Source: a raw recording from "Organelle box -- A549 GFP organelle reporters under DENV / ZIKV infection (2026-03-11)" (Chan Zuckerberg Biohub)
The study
Live A549 human lung adenocarcinoma cells, each well carrying one GFP-tagged organelle marker, are imaged every 6 h on a spinning-disk confocal, either uninfected (two replicate wells) or infected with Dengue or Zika virus.

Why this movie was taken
It is one of 9 Dengue fields (well C5) filmed with the EDC4 marker; comparison fields come from uninfected wells A5 and B5 and Zika well D5. It was not chosen for what it shows and may be uneventful. Left panel: GFP-tagged EDC4, a P-body marker, as a maximum projection that may not span the cells' whole depth, gamma 0.7, contrast fixed across movies; the brightest parts can saturate. Right panel: label-free phase of the same field, one plane. Scale 0.353 µm per pixel. Only 4 frames, at 0, 6, 12 and 18 h after the first frame; filming began a few hours after virus was added, dose not given. No channel reports which cells are infected. Cells can move, divide or detach unseen between frames. No correction for bleaching, drift or focus was added. Fields of one well may overlap and are not independent replicates.

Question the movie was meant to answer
Do the distribution and brightness of GFP-tagged EDC4, and the cells' shape and number, change over 18 h in a Dengue-infected well, and how does this compare with uninfected and Zika-infected wells?

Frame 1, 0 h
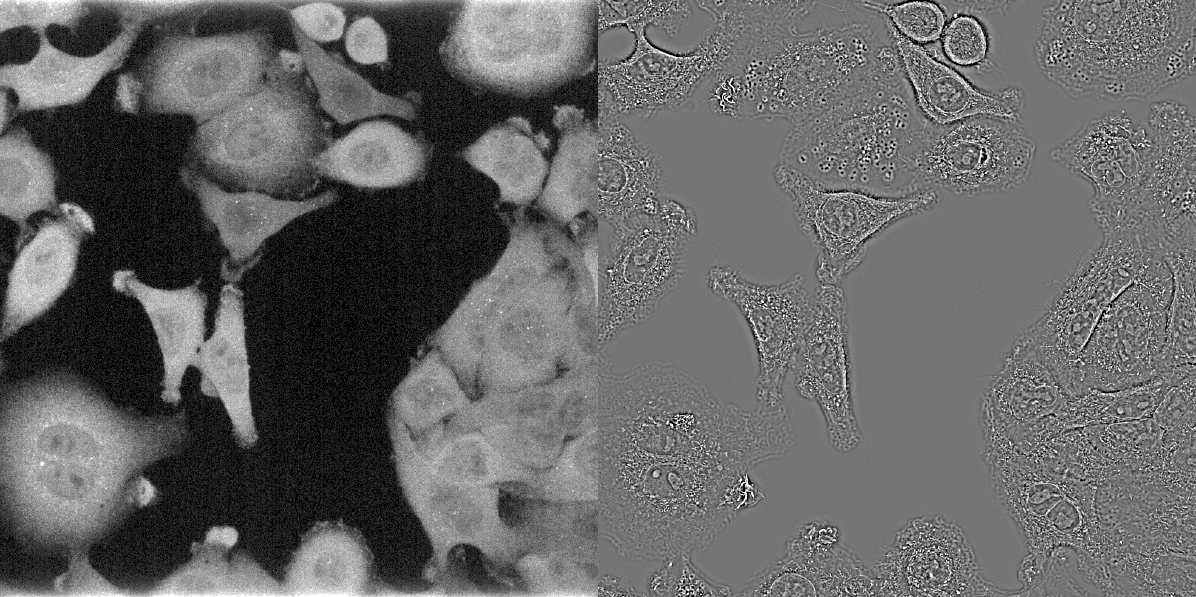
EDC4 is the scaffold on which cells assemble the mRNA decapping machinery, bringing DCP2 together with its activators so that XRN1 can degrade the uncapped transcript. It exchanges between a dissolved cytoplasmic pool and P-bodies, condensates that also hold translationally silent mRNA. Dengue's plus-strand RNA genome is translated and copied at ER membranes, and it stalls XRN1 to leave a short noncoding RNA. In other cell lines dengue and West Nile virus reduce P-bodies late in infection, so the test here is whether EDC4 redistributes over 18 h.

At this point most EDC4 is dispersed through the cytoplasm. Only a few small puncta stand out, for instance around the nucleus of the triangular cell and in the large spread cell below it. Nuclei show some signal too, with darker nucleoli, though a projection adds cytoplasm above and below. Brightness varies between cells, probably through expression and thickness, so it cannot identify infected ones.

The A549 cells are subconfluent: a cohesive epithelial island faces looser spindle-shaped and spread cells with ruffled edges. Two neighbouring cells are rounded, perhaps after division. Some flat cells are packed with round vesicles, vacuoles or lipid droplets, whose cause this frame cannot show. Widespread death is not evident, as expected this early.

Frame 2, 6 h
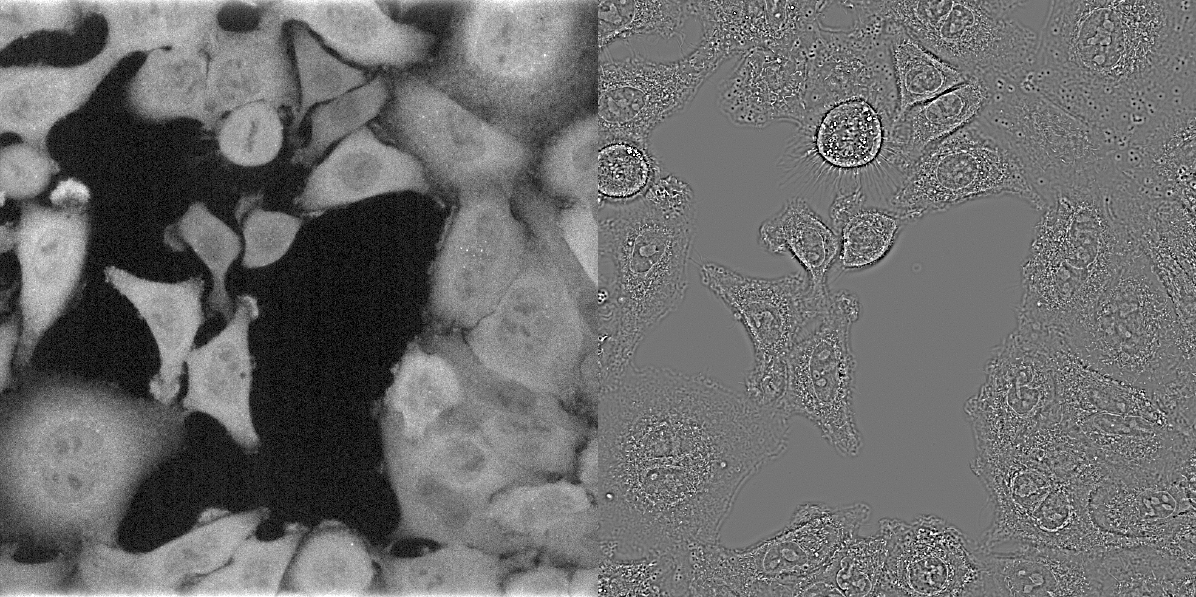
The cells are still proliferating and closing gaps 6 h on, covering about 70% of the field instead of 57%, so this field shows no sign of cell-cycle arrest or widespread death. One cell is in metaphase: it has rounded up on retraction fibres, its EDC4 fills the cytoplasm evenly, and the aligned chromosomes form a bar that excludes it. It stands where a flat, vesicle-packed cell lay and is itself granular, so it is probably that cell. Another cell, beside a ruffling neighbour, has rounded and lost its nuclear outline, so it is probably mitotic too. Smooth EDC4 fits mitosis, when P-bodies dissolve in human U2OS cells (PMC3534667), and need not be a viral effect. Where the triangular cell stood there are now two small, similarly dim cells, and a dim spindle cell nearby has likewise given way to two. These are probably daughters, though neither division was captured. They show few clear puncta. In U2OS cells P-bodies return within minutes of nuclear envelope reassembly, so recent division alone may not explain this. Upper cells have spread or migrated to meet the epithelial island.

Spread cells at the island's edge still carry a handful of bright EDC4 puncta in an otherwise dispersed pool. There is thus no general P-body loss yet, but without an infection marker these may be uninfected cells or cells early in infection.

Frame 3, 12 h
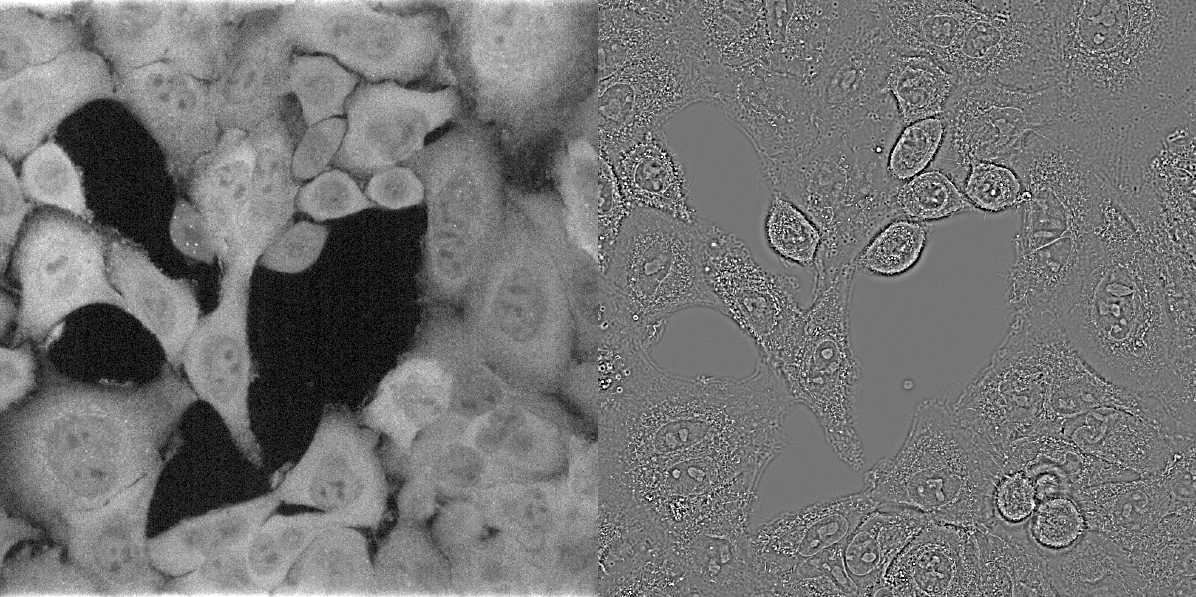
The population keeps growing and closing its gaps, so infection has caused no obvious arrest or mass death at 12 h. The metaphase cell is gone, and several compact cells and a broad bright patch with two nuclei now occupy that area. These probably include its daughters, but 6 h intervals prevent a firm assignment. Spread and spindle cells have extended to join neighbours, dividing the open space into smaller pockets.

One of the two small dim cells, the presumed sisters, now holds several bright EDC4 puncta, while the other remains almost wholly diffuse. If they are sisters, both are at least 6 h past division. In U2OS cells P-bodies return within minutes of nuclear envelope reassembly and grow more numerous toward S and G2 (PMC3534667), so these puncta come late for simple post-mitotic regrowth. They more likely reflect later condensation of EDC4 with untranslated mRNA, through cell-cycle progress or stress, though which is not shown. Infection could also contribute. A difference between sisters is not unusual, since P-body number is not inherited in those cells.

The large spread cell keeps a few faint puncta, so there is still no general P-body loss. A cluster of rounded cells within the island could be dividing or detaching; one frame cannot tell.

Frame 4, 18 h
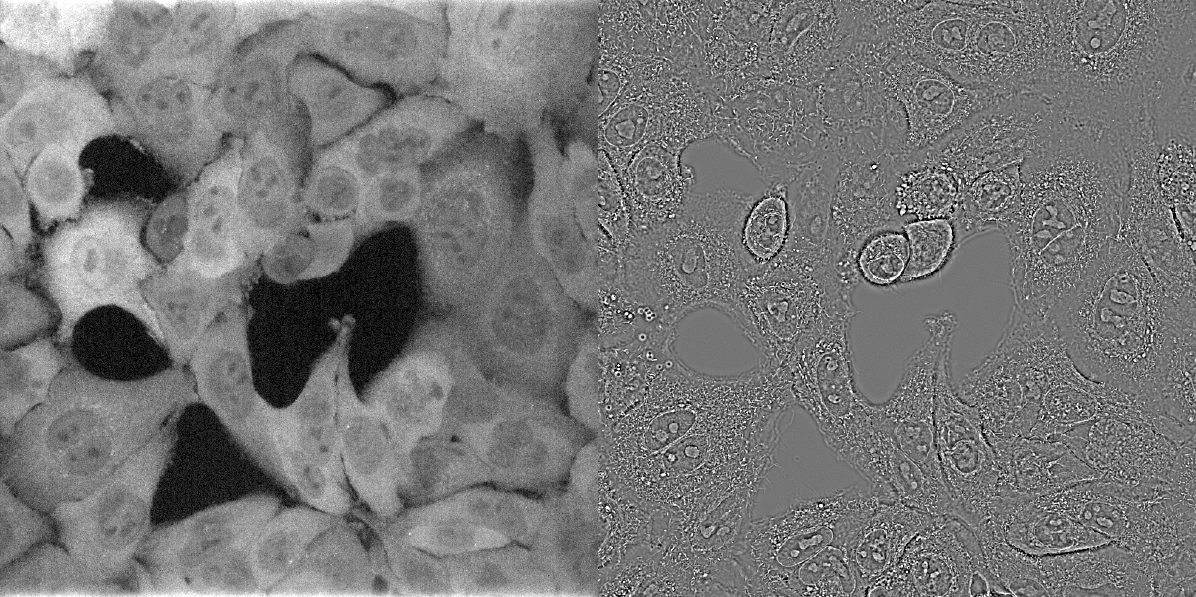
The dim, presumed post-mitotic cell has lost most of its bright EDC4 puncta: only faint specks remain by its nucleus, with about half the earlier contrast, while its cytoplasm still carries diffuse EDC4. The cell is also still compact, so it has not respread normally. EDC4 may have redissolved as mRNA returned to translation or stress eased, or through infection; a slight focus shift could also dim puncta.

Elsewhere EDC4 is almost wholly dispersed, with weak puncta in the large spread cell. This looks like dengue-driven P-body loss, but uninfected fields filmed over the same hours lose their puncta too, even within a single spread cell, so the fading needs no virus. Time in culture, growing density or bleaching are simpler explanations.

Flat cells now fill the place of the rounded cluster inside the island. Its cells may have divided and respread, or detached and let neighbours close over. At the main gap two compact cells abut, and one behind them bears bright granules or small blebs around its rim, possibly local stress. Two slender cells push a shared, blunt-tipped protrusion into the largest gap, and cells now cover about 89% of the field. Population-wide cytopathic death is not evident by 18 h.

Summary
EDC4 scaffolds the mRNA decapping machinery and moves between a dissolved cytoplasmic pool and P-bodies. Here the dissolved pool dominates throughout. At 0 h subconfluent A549 cells hold only a few small puncta. At 6 h cells are spreading into the gaps, a metaphase cell carries smooth cytoplasmic EDC4 excluded from its chromosomes, and a second cell has rounded. Two small dim cells occupy the triangular cell's place and are probably its daughters, while cells at the island's edge keep a few puncta. At 12 h the gaps have split into pockets, rounded cells have appeared inside the island, and one presumed daughter holds several bright puncta. By 18 h those puncta have faded to specks, flat cells fill the rounded cluster's place, and cells cover about 89% of the field. Dengue stalls XRN1, and flaviviruses disrupt P-bodies in other cells (PMC3939463). Here puncta fade, but they fade in uninfected fields as well, so growth and migration are the clear events and no dengue effect is separable.

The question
Partly answered, from one to three fields per condition. In this field EDC4 stays mainly diffuse and its few puncta are close to the detection noise. Puncta in two other fields of the Dengue well fall from about 34 to 7 and 17 to less than 1 per 10,000 µm² of cell between 0 and 18 h. Two uninfected fields, one from each well, fall as well, from about 22 to 4 and 69 to 16, so the loss is not evidence of dengue. One Zika field differs: its puncta dip at 6 h and then recover (about 23, 8, 19 and 25), with one spread cell holding a bright cluster at 18 h. A single field cannot establish a Zika effect. Median EDC4 brightness in cells changes little: about 5% lower at 18 h here, and 8 to 13% lower in the uninfected fields, which bleaching or spreading could explain. Cell cover rises from about 57% to 89% here, and also rises in the uninfected and Zika fields from lower starting densities. Cells become more numerous, and many loose spindle cells become polygonal neighbours, through division and probably entry from outside. Neither mass rounding nor loss is evident. Infected cells are not marked.

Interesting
1. A presumed daughter cell shows bright EDC4 puncta at 12 h that have mostly gone by 18 h. This could be a passing stress response, P-body remodelling during the cell cycle, or infection; regrowth just after mitosis is less likely, since that takes minutes in U2OS cells (PMC3534667). Confidence is moderate that the puncta faded and low on cause. Filming every 10 minutes with DCP1A, G3BP1 and viral RNA labels would distinguish P-bodies from stress granules and link them to infection.

2. Compact cells, including the presumed daughters, persist beside the gap from 6 to 18 h while neighbours flatten, and by 18 h one nearby cell has a granular or blebbing rim. They may have weak adhesion, early damage or crowding. Confidence is moderate for persistence, less for identity, since cells can exchange places unseen. Continuous tracking with caspase and adhesion reporters, in infected and uninfected wells, would test this.

3. Upper cells packed with round vesicles at 0 h look much less so by 12 and 18 h. One of them probably rounded up for mitosis by 6 h, and the rest spread. They could have consumed lipid droplets, whose breakdown by lipophagy dengue promotes in other cells (PMC3185800), or resolved endocytic vacuoles. Confidence is low, because phase shows one plane. A lipid dye, a lysosome marker and z-stacks would separate these.

